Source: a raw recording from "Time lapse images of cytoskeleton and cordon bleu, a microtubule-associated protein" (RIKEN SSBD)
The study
The authors ask how microtubules affect condensate formation and actin assembly by the actin nucleator Cobl (cordon-bleu) at epithelial junctions, using cell recordings and assays with purified proteins.

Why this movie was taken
It belongs to a set of cell-free TIRF actin polymerization assays comparing actin alone, actin with Cobl, and actin with Cobl plus microtubules. This is the last condition: 1 µM rabbit skeletal muscle actin (20% Alexa Fluor 488-labelled), mixed as monomers into polymerization buffer with 100 nM purified FLAG-tagged full-length mouse Cobl and 8 µM taxol-stabilized microtubules. Grey is actin only; Cobl and microtubules are present but not imaged. Room temperature, 0.5% methylcellulose; the glass carries inactivated (NEM) myosin to tether filaments. One panel, 82 µm field, 0.16 µm per pixel; 91 frames, 10 s apart, 0 to 15 min. Time zero is the first frame; the delay after mixing is unknown. Lightly smoothed, fixed contrast, no bleach or drift correction; brightness is not comparable between movies.

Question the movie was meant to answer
How does actin assemble over time, in amount and arrangement, when both Cobl and microtubules are present?

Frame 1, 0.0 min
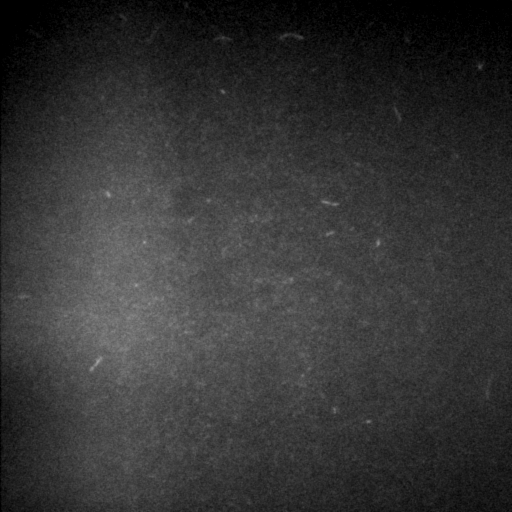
Actin is at the very start of assembly here, still mostly monomer, with a few filaments already past nucleation. In this purified system, ATP-actin must form a small, unstable nucleus before it can elongate, mainly from the barbed end, and that step limits the rate. From other work, Cobl lowers the barrier by gathering several monomers through its WH2 domains. Cobl also binds microtubules, so the taxol-stabilized polymers could concentrate it and turn their walls into sites of actin nucleation, or instead sequester it. The experiment tests which, through how much actin assembles and whether it is scattered, bundled or laid out along unseen tracks.

About a dozen short filaments and specks lie far apart, the longest roughly 4 µm, over a diffuse haze probably due largely to unpolymerized labelled actin under uneven illumination. At typical barbed-end rates for 1 µM actin, about 1.5 µm per minute, such lengths suggest a few minutes of growth before recording, unless the filaments annealed or were carried over as seeds. Some bend, as expected of single filaments loosely held by NEM-myosin. They share no clear orientation, and a few faint streaks near the centre are too weak to assign to microtubules. Nothing yet shows which filaments Cobl nucleated.

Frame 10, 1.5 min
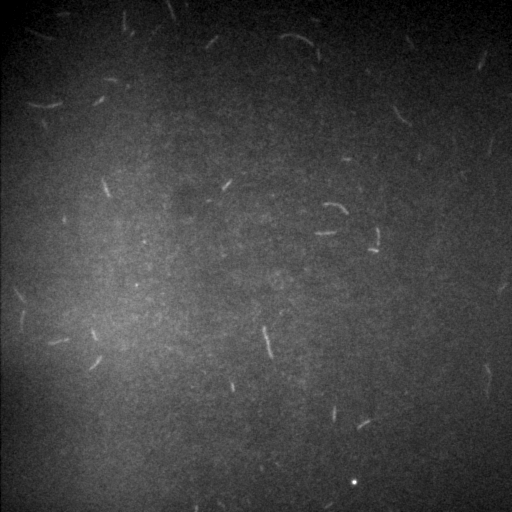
Actin has moved into steady elongation while the number of filaments at the surface rises, from about a dozen to roughly three dozen. Several filaments can be followed as they add subunits: the curved one at the upper edge goes from about 4 to 6 µm, and two short ones near the middle and left gain about 2 µm each. That is roughly 1.3 µm per minute, close to the rate expected for free barbed ends in 1 µM actin, so Cobl and microtubules are not obviously slowing these ends. One filament at lower left barely lengthens, perhaps because its end is blocked or stuck.

Not every new filament was nucleated in view. One below centre appears by 0.7 min already nearly 4 µm long, too long to have grown there since 0.5 min, so it probably settled from solution and then kept elongating. The count therefore mixes nucleation with capture by NEM-myosin. Filaments remain separate and variously oriented, with no bundles or microtubule-like tracks. A compact bright spot has just appeared, but its identity is unknown.

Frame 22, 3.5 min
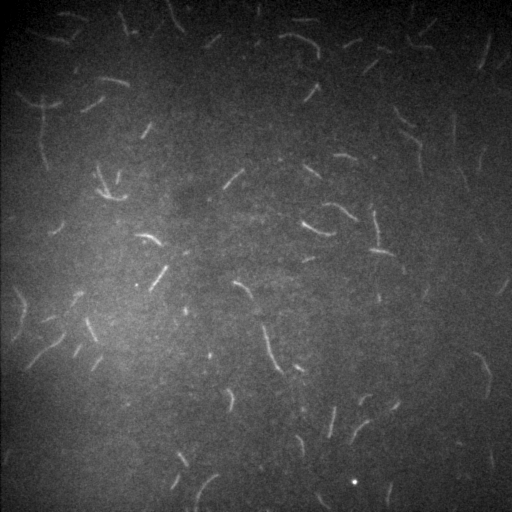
Actin elongation continues at a steady rate, so monomer is not yet visibly limiting, while the surface count rises from roughly three dozen to over sixty. The long filament below centre grows from about 5 to 8 µm, or 1.5 µm per minute. Its upper end holds still and the lower one advances, as expected of a free barbed end opposite a slow pointed end. A short filament above centre also extends from one end, at about 1.2 µm per minute. One at lower left remains about 2.7 µm long, consistent with a blocked end.

Much of the added actin arrives preformed. Filaments about 4 µm long appear left of centre within 20 s, when growth would supply only about 0.5 µm, so NEM-myosin probably captured them from solution. Arrowhead and T-shaped contacts form as separate filaments meet, which gives no evidence of branching. No filament emerges from the bright spot, and no bundles or shared tracks show microtubules organizing actin yet. Cobl could still be nucleating in solution, on microtubules beyond the TIRF layer.

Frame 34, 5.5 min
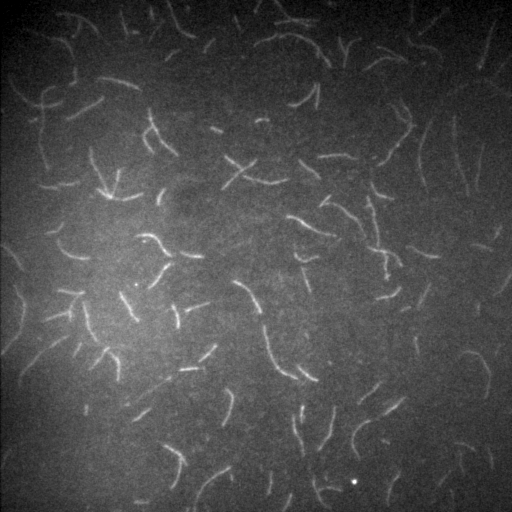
Actin still adds subunits at a nearly constant rate while new filaments keep arriving, so assembly has not yet reached a visible plateau; the surface count climbs from just over sixty to about a hundred. The long filament below centre goes from about 8 to 11 µm and its upper neighbour from about 4 to 7 µm, 1.3–1.5 µm per minute, each from one advancing end. At least two filaments on the left hardly lengthen, suggesting blocked ends.

Several filaments can now be followed from specks under 1 µm to about 3 µm, swivelling early on as if held at one point. They probably formed recently, in view or just above the glass, so nucleation continues. Others, about 5 µm long, appear within 20 s and must have landed preformed.

In the star at left, one arm grows into the meeting point while two extend outward, which favours chance contact over branching. Filaments cross more often but form no clear bundles or shared tracks, so microtubules are not visibly organizing actin at this surface.

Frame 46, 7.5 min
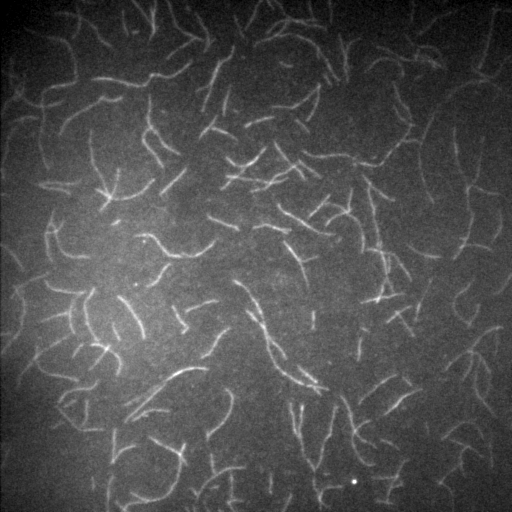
Actin filaments keep elongating at an almost unchanged rate and have begun to link into a loose mesh, because growing ends now reach neighbours and more filaments land. Isolated filaments left of centre gain about 2.5–3 µm, or 1.3–1.5 µm per minute, so monomer depletion is not yet visibly slowing free ends. The surface count reaches perhaps 140, but contacts make it uncertain.

The gap between the long filament below centre and its upper neighbour closes by about 6.5 min, as the upper one's growing end reaches the lower one's slow end. A similar join forms left of centre. These could be end-to-end annealing or just overlap; uniform labelling cannot tell. Such joins make apparent lengths unreliable: the arc at lower left gains about 9 µm, too much for growth alone.

A filament about 10 µm long lands across the long one within 20 s, so solution assembly is keeping pace. Some filaments briefly run side by side, but orientations stay mixed, without sustained bundles or microtubule-like tracks.

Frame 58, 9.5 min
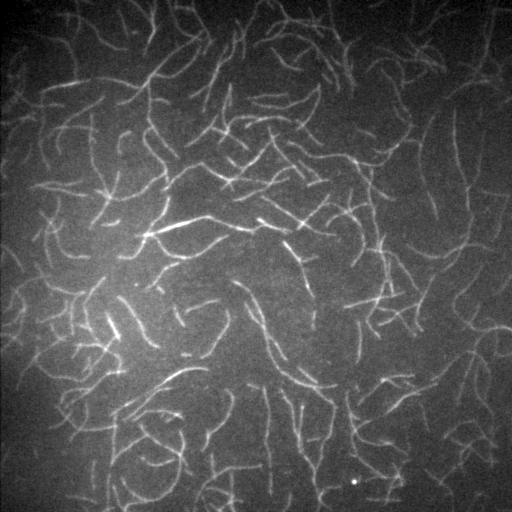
Actin is still polymerizing without a visible slowdown, and the first actin bundles seem to form by two routes. Left of centre, one filament grows from about 8 to 10.5 µm with its upper end still, roughly 1.2–1.5 µm per minute, so free monomer remains ample.

A straight, unusually bright segment about 11 µm long appears left of centre within about 10 s, bridging a filament crossing and the slow end of another filament. Growth would add only about 0.25 µm in that time, so it was probably captured from solution, and its brightness suggests more than one strand. A shorter filament further down on the left doubles more gradually. A bright spot sits near its upper end by 8.0 min, and the doubled stretch then spreads along it at about 1.3 µm per minute, to about 3 µm by 9.5 min. That is the pace of a free barbed end, so a second filament probably grew along the first rather than landing whole. Methylcellulose crowding, crosslinking by Cobl or an unseen microtubule could each hold such strands together; actin signal alone cannot separate these.

Landings and growing ends are also tightening the mesh, making filament counts unreliable. Most actin remains dispersed and variously oriented.

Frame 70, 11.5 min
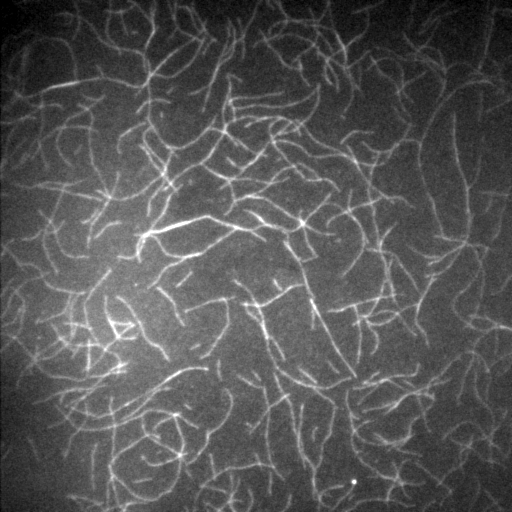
Actin assembly continues at its earlier pace, and the surface mesh is now being built as much by captured long filaments as by local growth. Left of centre, the filament with a still upper end gains about 2.6 µm, and a short neighbour closes a gap of roughly 3 µm to reach the next filament. Both correspond to 1.3–1.5 µm per minute, so monomer is still not visibly limiting, even after this much polymer has formed.

Right of centre, an almost straight length of about 14 µm joins an existing filament within 20 s. Growth would supply only about 0.5 µm, so a preformed filament landed, or a loose free end settled into the TIRF layer. A link of 8–9 µm appeared just before, also probably captured.

The straight bundle gains actin at its left end at 9.7 min, when a curled, multistranded piece about 4 µm long appears there within 10 s; its core then holds position and brightness. At lower left, three strands fan out from the doubled filament after about 9.8 min and lengthen together, the lowest at roughly 1.2 µm per minute. Their growing ends point away from the pair, so they were either nucleated or held there at their slow ends. Elsewhere, bright nodes form mainly where filaments cross. Straightness hints at, but cannot establish, an underlying microtubule; overall orientation remains mixed.

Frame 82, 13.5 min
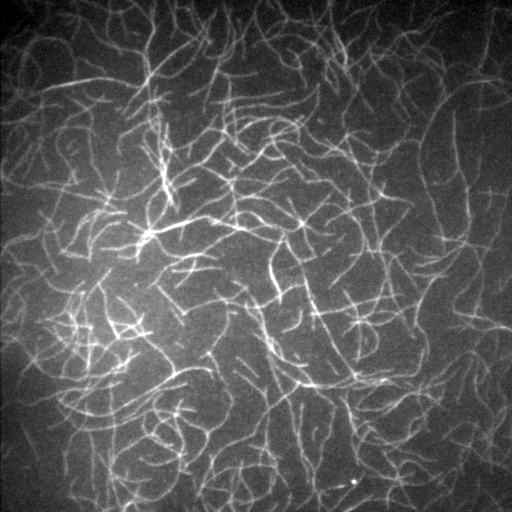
Actin is now gathering into bundles as well as spreading through the mesh, the clearest sign so far of strands being held together. Above left of centre, a crossing of a few filaments becomes a multistranded bundle from about 12.5 min. Its bright core reaches nearly 9 µm by 13.5 min, with strands splaying from both ends. It brightens in steps, near 12.5 and 13.3 min, which suggests repeated recruitment rather than one landing. The straight bundle gains more strands at its left end around 12.3–12.5 min, where filaments radiate from a bright node, and another bundle thickens below centre from 13.0 min.

Near the centre, a short filament about 3 µm long is joined within 20 s by a bowed one of about 10 µm. Only their shared stretch is bright, at about the sum of the two, so pairing at the surface explains it without a ready-made bundle. Right of centre, a filament extends roughly 2 µm to meet its neighbour by about 12.2 min, so elongation has not clearly slowed.

Cobl bridging actin to a hidden microtubule would fit these shared axes. Cobl crosslinking actin alone, methylcellulose crowding or rising filament density could do the same; 0.5% methylcellulose is above the level that bundles actin by itself in other work [PMC2443286]. Most of the mesh remains unaligned.

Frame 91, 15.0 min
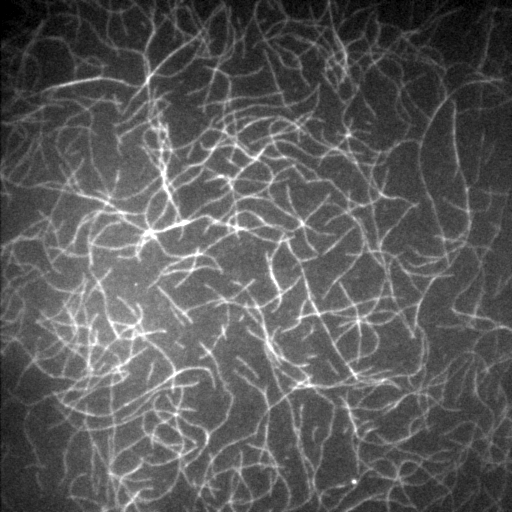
Actin is still polymerizing at the end of the recording, with no plateau, while its bundles become linked rather than steadily thicker. Left of centre, one filament gains about 2.2 µm, and the free end of a long filament at right gains nearly 2 µm. Both correspond to 1.2–1.5 µm per minute, so monomer remains available to free ends.

The splayed bundle extends downward and meets the older bundle by about 14.5 min, forming one connected assembly. Its core does not brighten further, though its upper strands gain some actin. They part and rejoin around gaps about 1 µm wide, which may be bends or simply crossings, so strands there do not follow one straight axis. Flexible actin filaments joined at contacts are enough to explain that part, without excluding a microtubule in the core. Nearby, a star-shaped junction gains a brighter strand by about 14.3 min, and another crossing brightens, probably through new captures.

Actin thus ends as a dense, mostly unaligned mesh with local bundles. Microtubules do not visibly template it here; whether they alter Cobl's nucleation requires the companion conditions.

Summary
Purified actin assembles by slow nucleation, followed by barbed-end elongation; NEM-myosin then holds filaments at the glass. At 0 min about a dozen short filaments were present. The surface count rose to roughly three dozen by 1.5 min, over sixty by 3.5, about a hundred by 5.5 and perhaps 140 by 7.5 min, after which contacts made counting unreliable. Traceable free ends grew at about 1.2–1.5 µm per minute throughout, so monomer depletion never visibly slowed them. Some filaments grew from specks, but many arrived several micrometres long within 20 s, so the surface mixes local assembly with capture from solution. Filaments began linking into a loose mesh around 7.5 min. Bundling began near 8 min, when a second filament apparently grew along another; a straight bright bundle appeared at 9.5 min and gained strands at one end at 9.7 and 12.3–12.5 min. A multistranded bundle brightened in steps from about 12.5 min and met it by about 14.5 min. Actin ended at 15 min as a dense, mostly unaligned mesh with local bundles, still growing.

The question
This movie answers the question partly. It shows how actin assembles when Cobl and microtubules are both present: surface filament accumulates continuously without a plateau (0, 3.5, 7.5, 11.5 and 15 min), first as separate filaments, then as a mesh with sparse bundles (11.5 and 15 min). Orientations stay mixed, and no actin pattern clearly follows a microtubule. Alone it cannot show whether microtubules raise or lower Cobl's activity, because neither is imaged and capture inflates the count. The companion recordings suggest an effect. At 15 min the detected filament length is about 3.3–4.6 mm per field in three recordings with Cobl and microtubules, against 1.6–2.7 mm in two with Cobl alone and 1.7 mm in one with actin alone. At 3.5 min the microtubule recordings are not ahead of Cobl alone, so the gain builds later. With so few recordings and unknown start times, replicates with matched mixing times, and filament number and length scored separately, would be the fairest test.

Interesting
First, free ends here keep a near-constant rate close to that expected for 1 µM actin. In the two recordings with Cobl alone, isolated filaments lengthened more slowly before 6.5 min (median about 0.4–0.6 µm per minute) than in the three with microtubules (0.9–1.6) or the one with actin alone (about 0.8). Microtubules may therefore relieve a brake that Cobl puts on elongation, perhaps by holding Cobl away from monomers or filament ends. I am fairly confident of the rate here, less of the comparison, and the mechanism is a guess. Single-filament rates across Cobl and microtubule doses would test it.

Second, a few filaments barely lengthen while neighbours grow, such as one at lower left that stays near 2.7 µm until 3.5 min. Cobl, a contaminating capper or myosin attachment could block their ends. Confidence is moderate that growth is stalled, low on cause. Labelled Cobl and different tethering would separate these.

Third, bundles arise in two ways: by capture in steps, and probably by one filament growing along another at the normal elongation rate. Microtubules are not required, because bright bundles also form with Cobl alone, and filaments pair side by side even in actin alone. Methylcellulose above 0.2% bundles actin by itself [PMC2443286], so crowding at 0.5% is a strong candidate. Three-colour TIRF, with lower methylcellulose, would show whether Cobl or microtubules add to it.

